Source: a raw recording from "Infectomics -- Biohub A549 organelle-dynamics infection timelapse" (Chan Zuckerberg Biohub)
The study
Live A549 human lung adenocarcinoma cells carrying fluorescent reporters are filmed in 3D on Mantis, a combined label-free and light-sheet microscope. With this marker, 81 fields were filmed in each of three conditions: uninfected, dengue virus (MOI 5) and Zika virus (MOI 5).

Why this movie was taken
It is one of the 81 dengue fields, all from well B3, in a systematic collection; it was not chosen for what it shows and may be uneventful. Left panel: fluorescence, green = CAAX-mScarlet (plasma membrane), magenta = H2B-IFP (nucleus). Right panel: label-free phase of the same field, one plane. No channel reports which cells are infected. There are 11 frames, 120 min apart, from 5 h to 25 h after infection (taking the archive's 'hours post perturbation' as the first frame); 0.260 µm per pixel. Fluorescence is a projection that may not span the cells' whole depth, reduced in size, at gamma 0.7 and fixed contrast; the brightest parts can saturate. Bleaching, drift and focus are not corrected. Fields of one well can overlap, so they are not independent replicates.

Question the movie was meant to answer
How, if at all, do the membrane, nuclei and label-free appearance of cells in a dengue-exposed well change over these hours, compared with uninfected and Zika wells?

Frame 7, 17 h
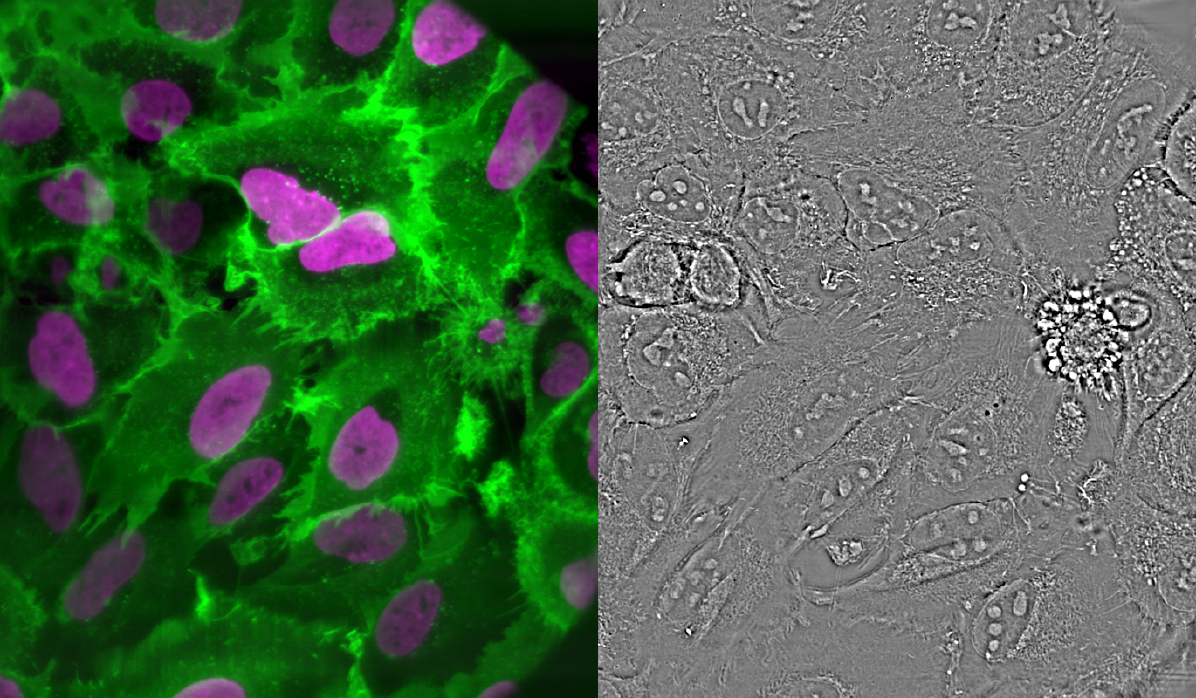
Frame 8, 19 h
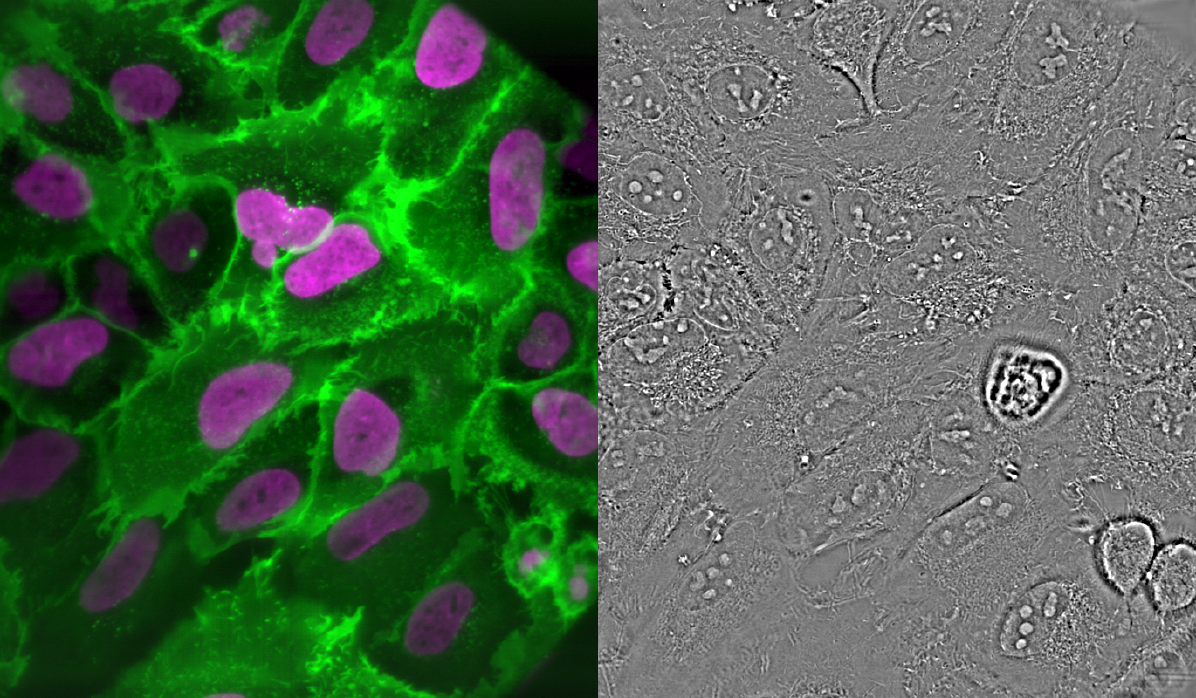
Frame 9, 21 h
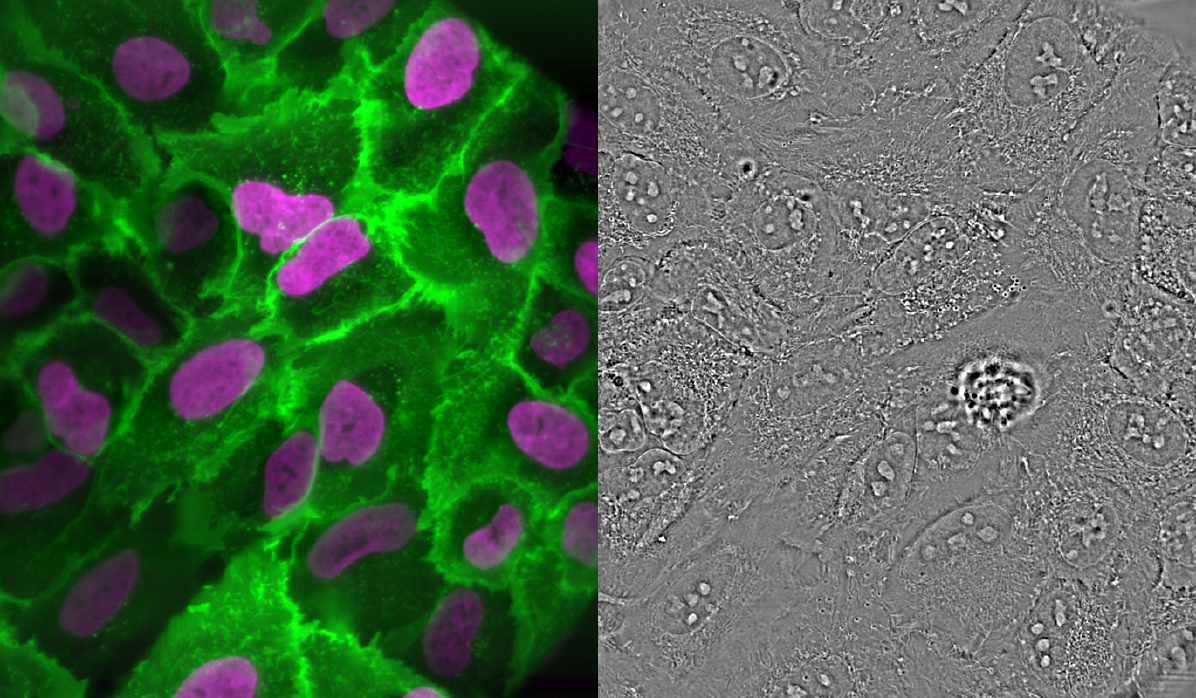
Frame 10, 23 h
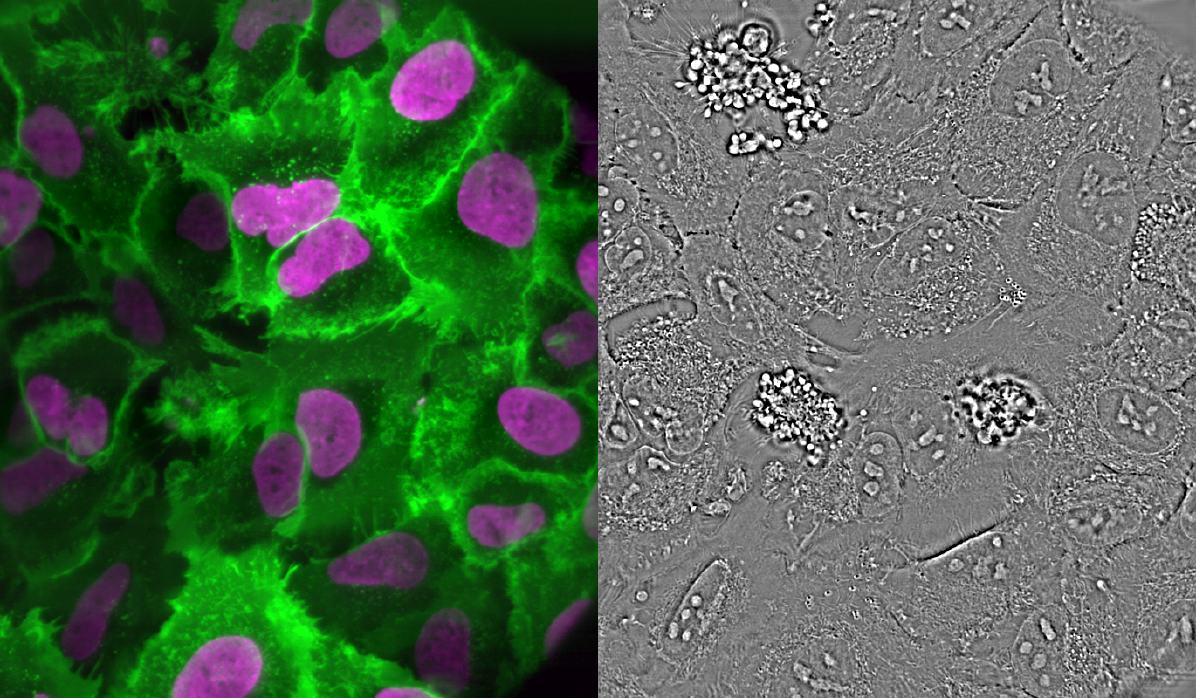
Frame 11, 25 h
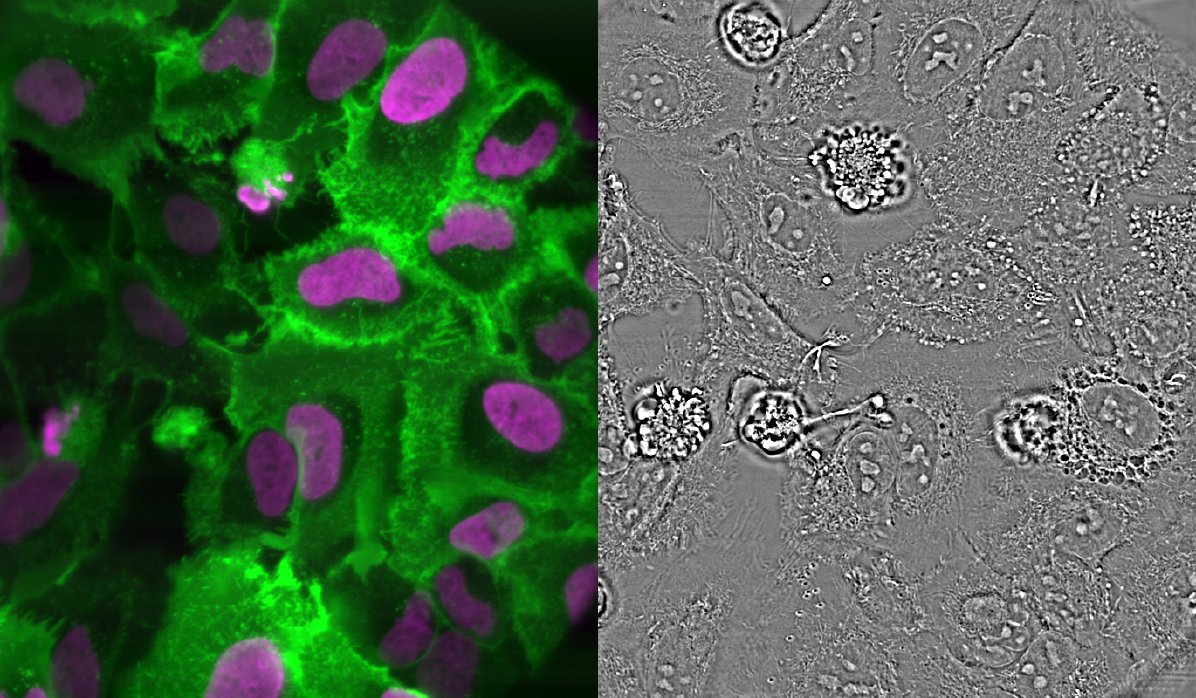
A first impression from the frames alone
A surviving cell fills with vesicles around an intact nucleus within one 2 h interval, next to a corpse. In phase this cell is unremarkable at 23 h. At 25 h it is packed with round, phase-dark vesicles around a nucleus that still has its outline, H2B and nucleoli. It has neither blebbed nor contracted, so it does not look like the apoptotic cells. Inference: (a) ER-derived vacuolation, known in Zika-infected cells and less expected for dengue; (b) macropinosomes or phagosomes in a cell engulfing the corpse, which lies against it at 25 h; (c) endolysosomal swelling from stress. The contact with the corpse makes (b) a real competitor to a viral explanation. This is one cell in the last frame, so its fate is unknown.

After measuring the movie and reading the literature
A few virus-exposed cells suddenly fill with vacuoles
About a day after dengue virus was added, 3 of about 54 lung cells in three films became crowded with fluid-looking bubbles around an intact nucleus within two hours, and two of them were not beside a dead cell; whether the virus caused it is untested.

What cannot be settled comes first. There is no viral, ER, lysosomal or fluid-phase marker, one well per condition, one phase plane, and no frame after 25 h. Virus cause, compartment and fate are therefore untested. The available count does not reach significance: 3 of about 54 dengue-well cells against 0 of about 41 uninfected, p = 0.26.

What is seen is clear. At 23 h the cell is an ordinary spread A549 cell; at 25 h its cytoplasm is a foam of phase-dark, bright-rimmed vesicles, median 1.55 um, around a nucleus whose area, shape and H2B persist. Counts in its box go 9, 3, 37. Vesicles occur on all sides of the nucleus and in its focal plane, so overlying corpse blebs do not explain them.

The first reader saw one cell, touching a corpse. Other movies show corpse contact is not required. In dengue field 006001 two spread cells change in the same interval (vesicles 3 to 20 and 2 to 33) at 74 and 100 um from the nearest detected corpse. In one, the vacuoles are elongated sacs chained around the nucleus; that nucleus also shrinks by about 16%. In the same field, a cell that appears to hold an engulfed body for many hours has no dark vacuoles. A Zika cell shows broad phase-dark lumens around an indented nucleus from 21 h, with corpses nearby. None was seen in two uninfected movies in any frame, nor in dengue field 002008 in the frames inspected.

My reading, an inference, is infection-associated swelling of an internal compartment, more likely ER and nuclear envelope than endolysosomes. Against it: no significance, a negative dengue field, and CAAX-bright ridges near the sacs of one cell, which leave a plasma-membrane origin open. All three dengue-well cells changing in the last interval could be infection timing or late stress in the well.

The record has no paper. The nearest work I opened is a review of Zika's ER-derived vacuolation and paraptosis-like death (PMC6971992); the original Monel paper was not accessible. For dengue, vacuolated blood monocytes at 24 h are reported and tied to TNF-alpha (PMC8121593). What is left as new is a rapid, rare vacuolation in living dengue-exposed epithelial cells. It merits blind scoring of all 243 fields, with viral antigen and organelle markers.

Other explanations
1. Endolysosomal or macropinocytic swelling (methuosis-like), about 30%. For: V0 and B have many round 1.5-1.7 um vesicles; CAAX ridges near A's sacs. Against: chained perinuclear sacs in A and the Zika cell; no CAAX rings seen in V0 or B. Untested without markers.
2. Engulfing the corpse, under 10% as the general cause, not excluded for V0 alone (1 of 3 dengue-well cells touches a corpse). Against: A and B are 74 and 100 um from the nearest detected corpse (the detector missed a compact engulfed-looking body, about 45-55 um away by eye). The cell that appears to hold that body from 13-15 h to 25 h has bright granules and no dark vacuoles. The Zika cell has corpses nearby.
3. Late local or well-level stress (osmotic, light, medium), about 20%. For: all 3 dengue-well cells change in the last interval. Against: most neighbours are unaffected; the Zika cell starts at 21 h; uninfected wells clear.
4. Rare ordinary A549 vacuolation, about 20%. 0 of ~41 uninfected nuclei at 25 h still allows a rate of several per cent.
5. Optical artefact or overlying blebs, under 3%.
(Cause and compartment alternatives overlap, so these do not sum to 100%.)

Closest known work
Nearest opened: PMC6971992 (passages read), review describing the time-lapse and EM finding of Monel et al. 2017 that Zika causes extensive ER-derived vacuoles and paraptosis-like death. Same: appearance, live imaging. Differs: Zika; no dengue example in the passages read. Monel itself was not read (PMC5470047 tried, not available), so I could not check whether it tested dengue.
PMC8121593 (passages read): dengue in whole blood, 82.5% vacuolated mononuclear cells versus 24.1% mock at 24 h, tied to TNF-alpha. Same virus and hour; differs in cell type and fixed stain.
PMC7508361 (passages read): Zika-infected myoblasts, strong vacuolation by TEM at 48 h, paraptosis-like.
PMC9640912 (passages read): live ER imaging in dengue-infected U2OS; ER expansion, no vacuole passage returned.
PMC7697661, PMC9555206 (abstract openings only): Zika-induced vacuoles in neural progenitors.
PMC9267113 (abstract opening only): drug-induced vacuolation in A549, so A549 can vacuolate without virus.
Left as new: the event in single live dengue-exposed epithelial cells with its under-2-h onset.

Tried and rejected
First LoG detector masked out the true cell; discarded. Phase-CAAX correlation with small shifts: uninformative, |r| at most 0.10. Dark-area fraction alone is not specific: windows in uninfected fields reach 0.10-0.13, in dengue 002008 0.15. Fisher tests: none significant, p 0.16-0.55 across the counts tried. Not counted: dengue 002008 cell with sub-micron dark grains at 23-25 h; uninfected 002007 cell with a phase-bright granular rim; rounded uninfected cells with bright granules at 5-11 h; the Zika crescent cell at 25 h, which may be a rounded cell within a neighbour. Nuclear counts are automatic and approximate. Inspection was not blind.

